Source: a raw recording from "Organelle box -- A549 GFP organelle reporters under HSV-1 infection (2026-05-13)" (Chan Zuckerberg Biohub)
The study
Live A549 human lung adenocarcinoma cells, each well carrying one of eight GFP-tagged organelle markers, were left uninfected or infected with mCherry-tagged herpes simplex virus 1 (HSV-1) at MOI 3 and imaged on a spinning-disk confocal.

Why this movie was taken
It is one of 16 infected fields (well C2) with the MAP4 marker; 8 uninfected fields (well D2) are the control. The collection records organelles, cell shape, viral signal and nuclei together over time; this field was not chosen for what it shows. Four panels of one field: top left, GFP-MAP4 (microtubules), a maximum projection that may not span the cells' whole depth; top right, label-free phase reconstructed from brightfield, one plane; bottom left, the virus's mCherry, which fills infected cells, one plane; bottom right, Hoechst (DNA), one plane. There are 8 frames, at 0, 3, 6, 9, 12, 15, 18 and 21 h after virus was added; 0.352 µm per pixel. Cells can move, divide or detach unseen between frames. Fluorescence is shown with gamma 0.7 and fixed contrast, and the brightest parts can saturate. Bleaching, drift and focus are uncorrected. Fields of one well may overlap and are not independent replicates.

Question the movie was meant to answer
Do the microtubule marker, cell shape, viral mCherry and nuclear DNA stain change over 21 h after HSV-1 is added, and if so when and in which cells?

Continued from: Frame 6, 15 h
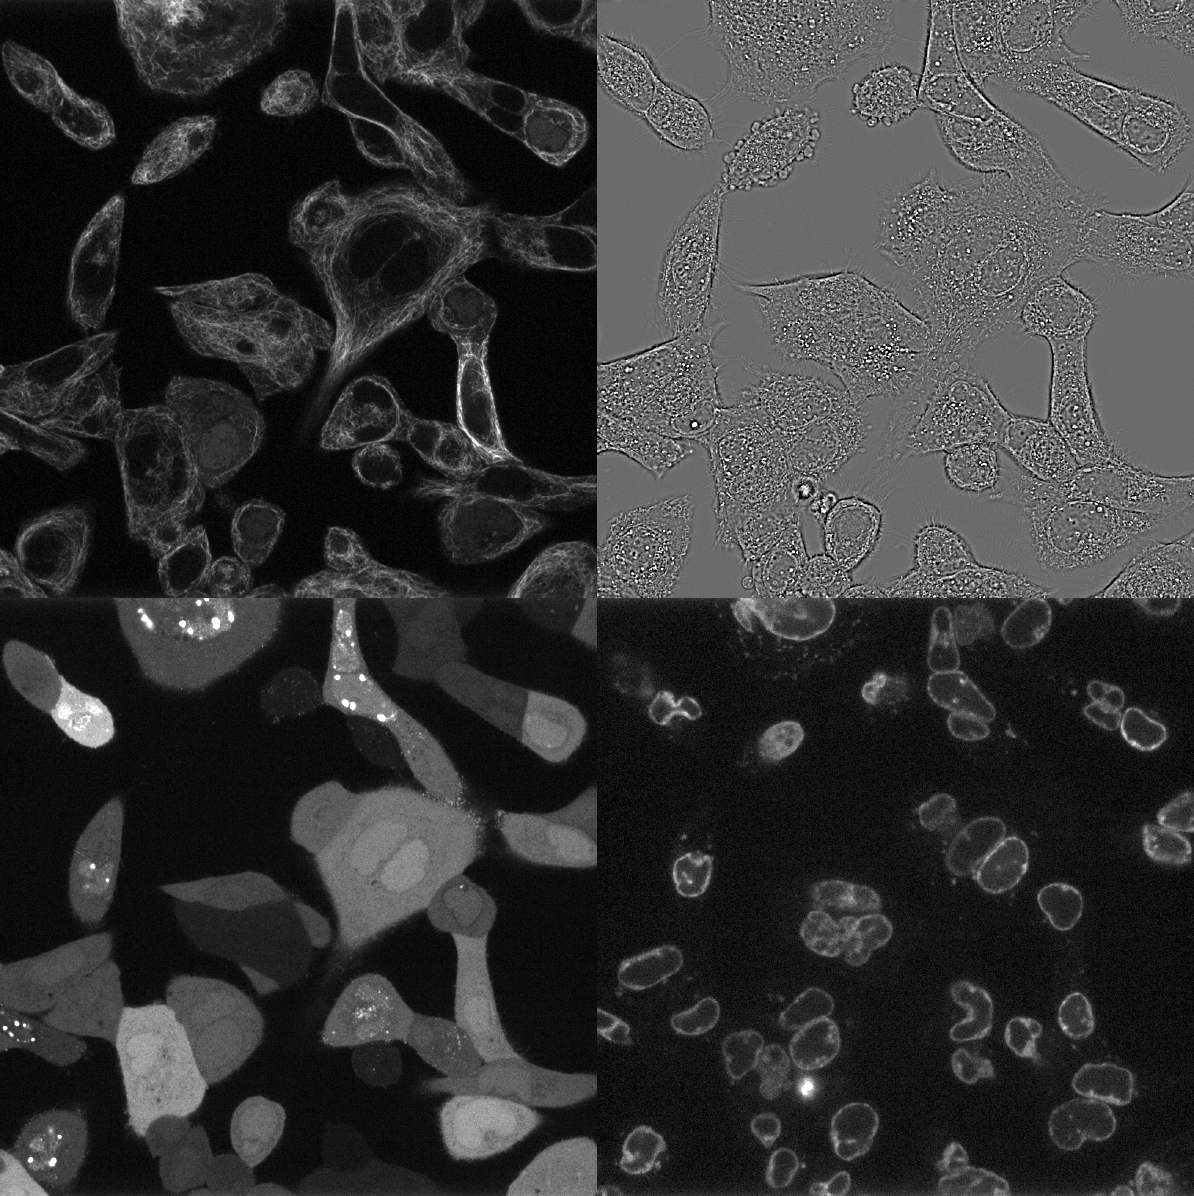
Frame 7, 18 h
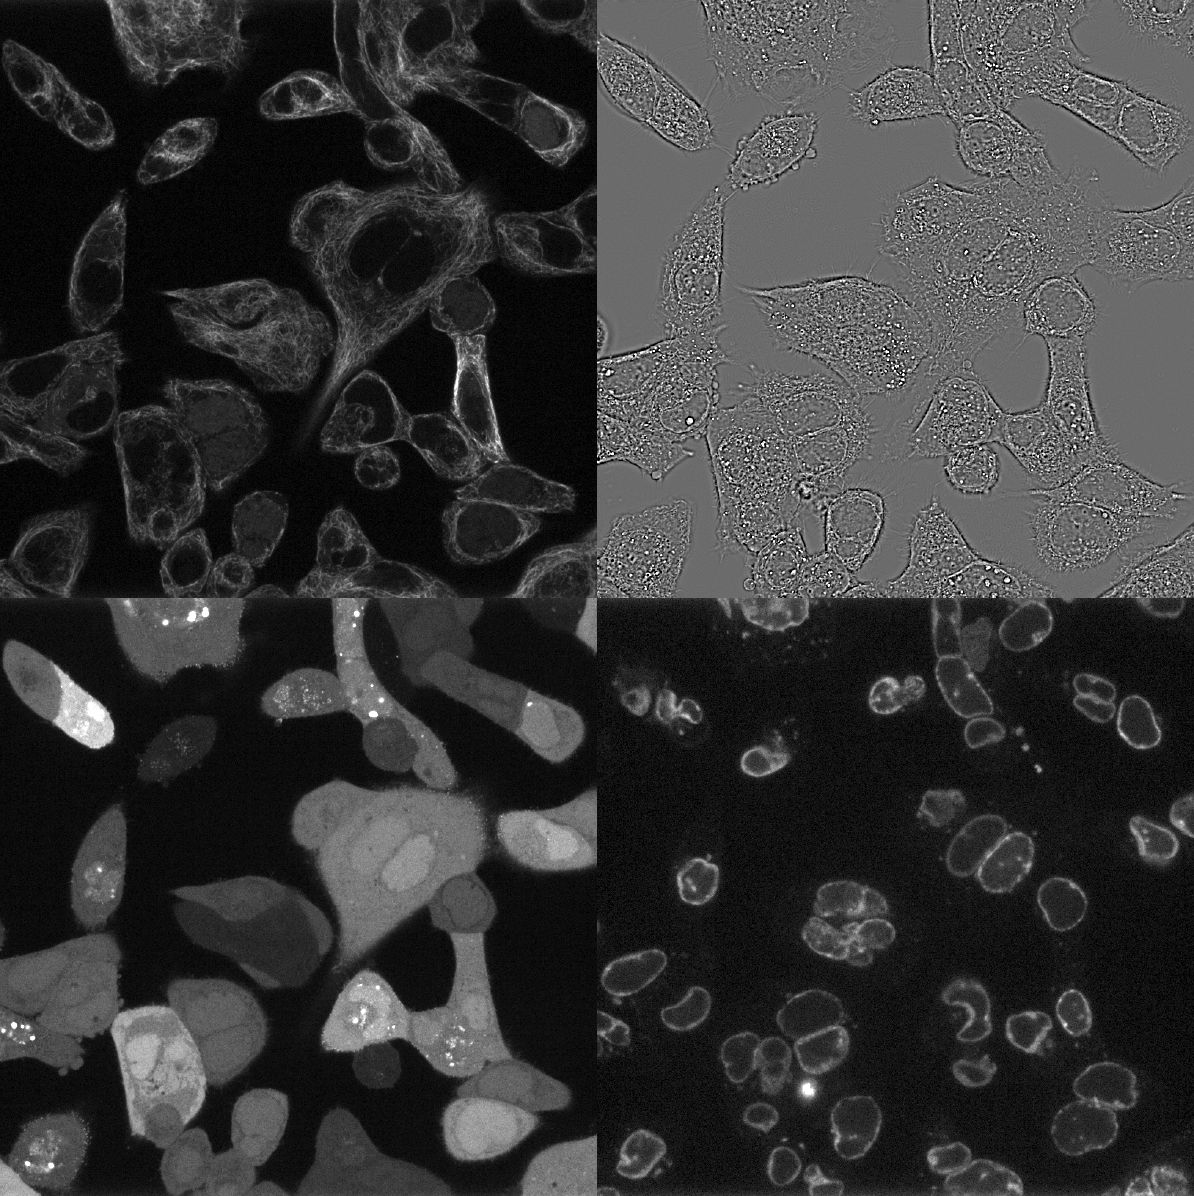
The last clear holdout has now entered visible infection. The elongated upper-left cell gains faint mCherry with puncta, and within the same three hours its textured chromatin gives way to a bright rim around a dim interior. This same-cell switch strengthens the link between viral expression and chromatin displacement, probably by replication compartments. Its earlier blebbing may therefore have been infection that the reporter did not yet show.

The blebbing round cell near the top respreads with clear microtubules as its mCherry climbs, so rounding was neither terminal nor a sign of late infection. The triangular cell below the large one doubles its mCherry and accumulates perinuclear deposits. Its neighbour has risen to the level of the narrow cell, but their microtubule arrays stay separate and the neighbour is still climbing while the narrow cell is nearly flat, so this is more likely a chance match than fusion. The top-left pair keeps a sharp boundary.

Microtubules persist in the large cell, but a cell at the lower-left margin that held clear filaments at 15 h now has mostly diffuse GFP-MAP4 in its cytoplasm, with a dark nucleus. Another oval cell near the bottom is diffuse over both nucleus and cytoplasm. Remodelling is therefore uneven in timing and in where the released marker goes.

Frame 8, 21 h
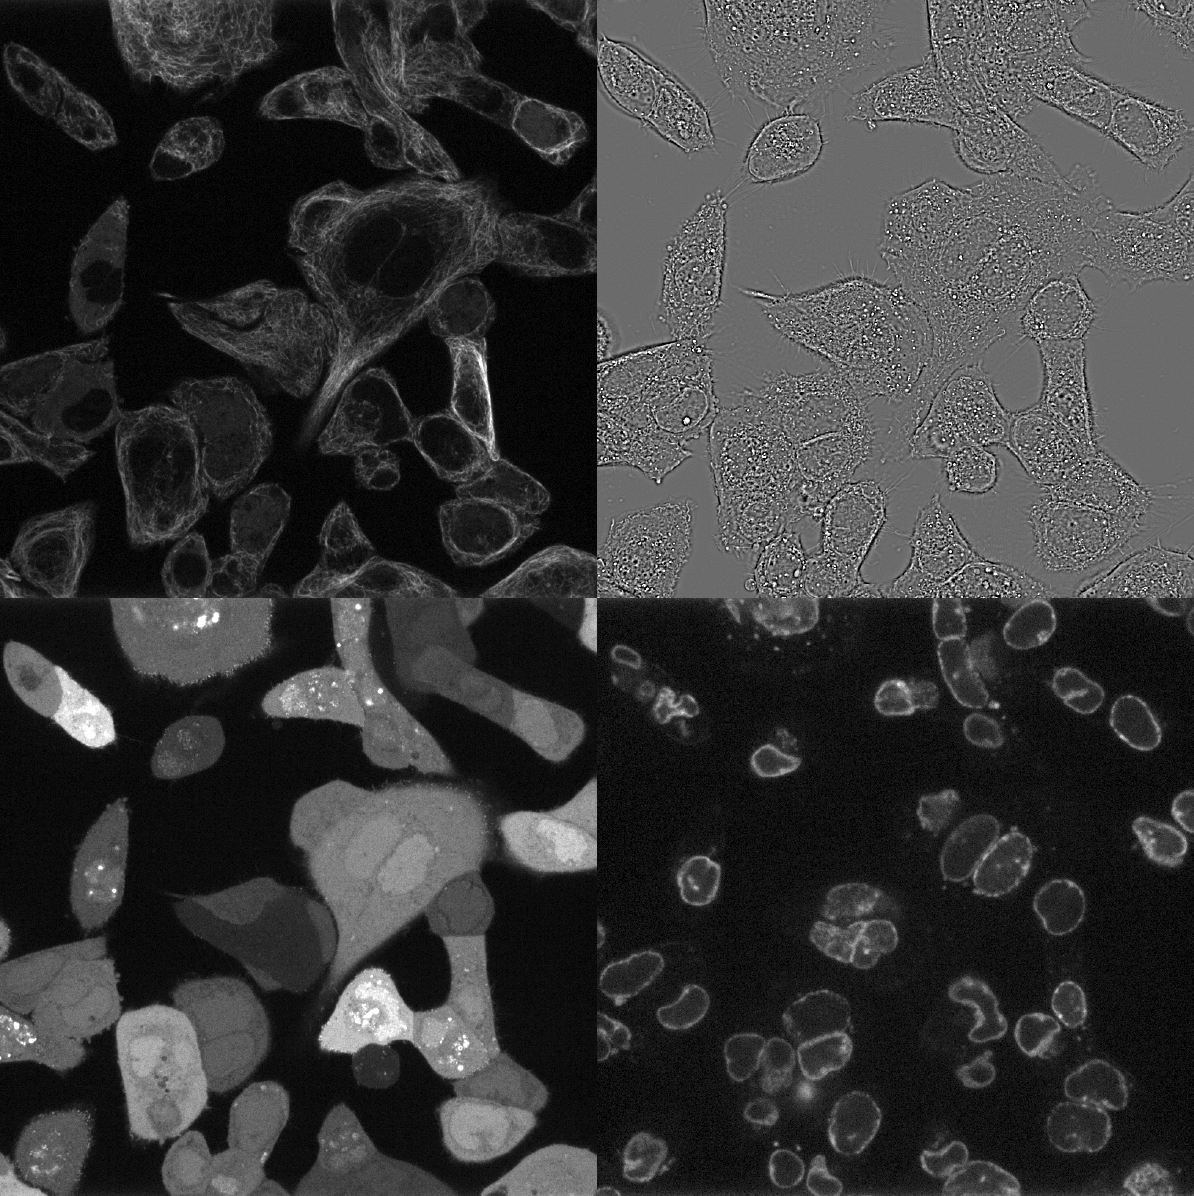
The infected colony has settled into a late state in which viral protein still builds up in the slower cells, while microtubule remodelling proceeds cell by cell. The triangular cell below the large one brightens again and accumulates more perinuclear mCherry deposits, and its neighbour now exceeds the narrow cell, while the large cell's signal barely changes. The last cell to respond, at upper left, gains mCherry and contracts from about 33 to 26 µm long, into a smooth oval tethered by thin fibres.

The spindle cell near the left edge loses its resolvable filaments: GFP-MAP4 turns diffuse in its cytoplasm and spares the nucleus. Its shape is kept, so rounding cannot explain this; microtubule disassembly or MAP4 release could. The lower-left margin cell that was already mostly diffuse at 18 h keeps the same pattern with fewer filaments. The large cell keeps its bundles.

The once-rounded cell near the top now matches the adjoining strip cell in mCherry, as does the small round cell beneath the strip, which fits fusion, catch-up or overlap. Hoechst rims persist, and a typical nucleus covers about 220 µm² against 160 µm² at 0 h, an enlargement uninfected nuclei do not match. Most cells remain attached and their covered area has held steady since 9 h, so 21 h shows no widespread lysis.

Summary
HSV-1 uses the cell's transport and gene-expression machinery. In other work, capsids ride microtubules to the nucleus, where viral replication compartments displace host chromatin (PMC5378911 describes the marginalised chromatin and enlarged nuclei). Here, A549 cells began with filamentous GFP-MAP4 networks and textured nuclei, and mCherry stayed at background through 3 h. By 6 h about six cells expressed it faintly, and Hoechst outlined the nuclear rim in most of them. The colony retracted at the same time, including cells without mCherry; some later respread. Viral expression spread unevenly at 9 h and climbed steeply by 12 h, when about half the nuclei were rimmed. Two pairs of neighbours probably fused, one by 9 h and one by 15 h. Late responders followed: the elongated upper-left cell was negative with textured chromatin at 15 h, then by 18 h had both mCherry and a Hoechst rim. Microtubules changed cell by cell. Many cells kept bundles, while a minority developed diffuse GFP-MAP4. At 21 h most cells remained attached, with mCherry and its deposits still increasing in some.

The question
Yes for all four readouts, with uneven timing. Viral mCherry appears at 6 h, rises most clearly from 9 to 12 h, and reaches nearly all cells by 21 h, though the multilobed-nucleus cell stays dim. Chromatin displacement tracks it best: clearly rimmed nuclei go from none at 0 h to about a quarter at 6 h and two thirds at 21 h, as against at most 7% in three uninfected fields, and the upper-left cell's switch between 15 and 18 h is the strongest case. Nuclei also enlarge. Overall Hoechst dimming is not specific, since uninfected nuclei dim too. Microtubule change is real but uneven: parallel arrays and bundles were there from 0 h, so the clear change is diffuse GFP-MAP4 in a minority from 12 h. Cell shape changes by 6 h and does not follow mCherry cell by cell, but cover shrinks from about 84 to 71% by 9 h while uninfected fields spread toward confluence, so the loosening belongs to the infected well. Fields of one well are not independent replicates, and three-hour gaps blur the order of events.

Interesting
1. Infected neighbours may fuse. At 6 h mCherry filled only the cell adjoining the large one; from 9 h two nuclei share one even signal. Two lower-left cells with different levels at 12 h share one by 15 h. The top-left pair keeps a sharp boundary, so mixing is not universal. Moderate confidence. Test with frequent imaging, a membrane label and differently coloured cells, with viral glycoprotein B blocked.

2. MAP4 may leave microtubules, or microtubules may disassemble, in only some infected cells, and in two patterns. The left spindle cell (21 h) and a lower-left margin cell (18 h) lose filaments while the nucleus stays dark; others gain signal over the nucleus, sometimes with filaments kept around it. The similarly infected large cell keeps its bundles. ICP0 dismantles microtubules in other work (PMC2882321). Confident in the difference, not its cause. Test by staining tubulin alongside MAP4, in optical sections, and tracking viral stage.

3. Viral mCherry forms bright puncta in some cells but stays diffuse in others, even bright ones. At 9 to 12 h most of the puncta lie inside or along the nuclear outline; the triangular cell below the large one instead gains perinuclear deposits between 15 and 21 h. The nuclear ones could be capsid or protein assemblies, and tagged capsid protein can aggregate in nuclei (PMC3432071), but the tagged protein here is not stated; the perinuclear ones could be assembly sites, aggregates or lysosomal material. Confident in the locations; low confidence in identity. Test with capsid, Golgi and lysosome markers, plus electron microscopy.

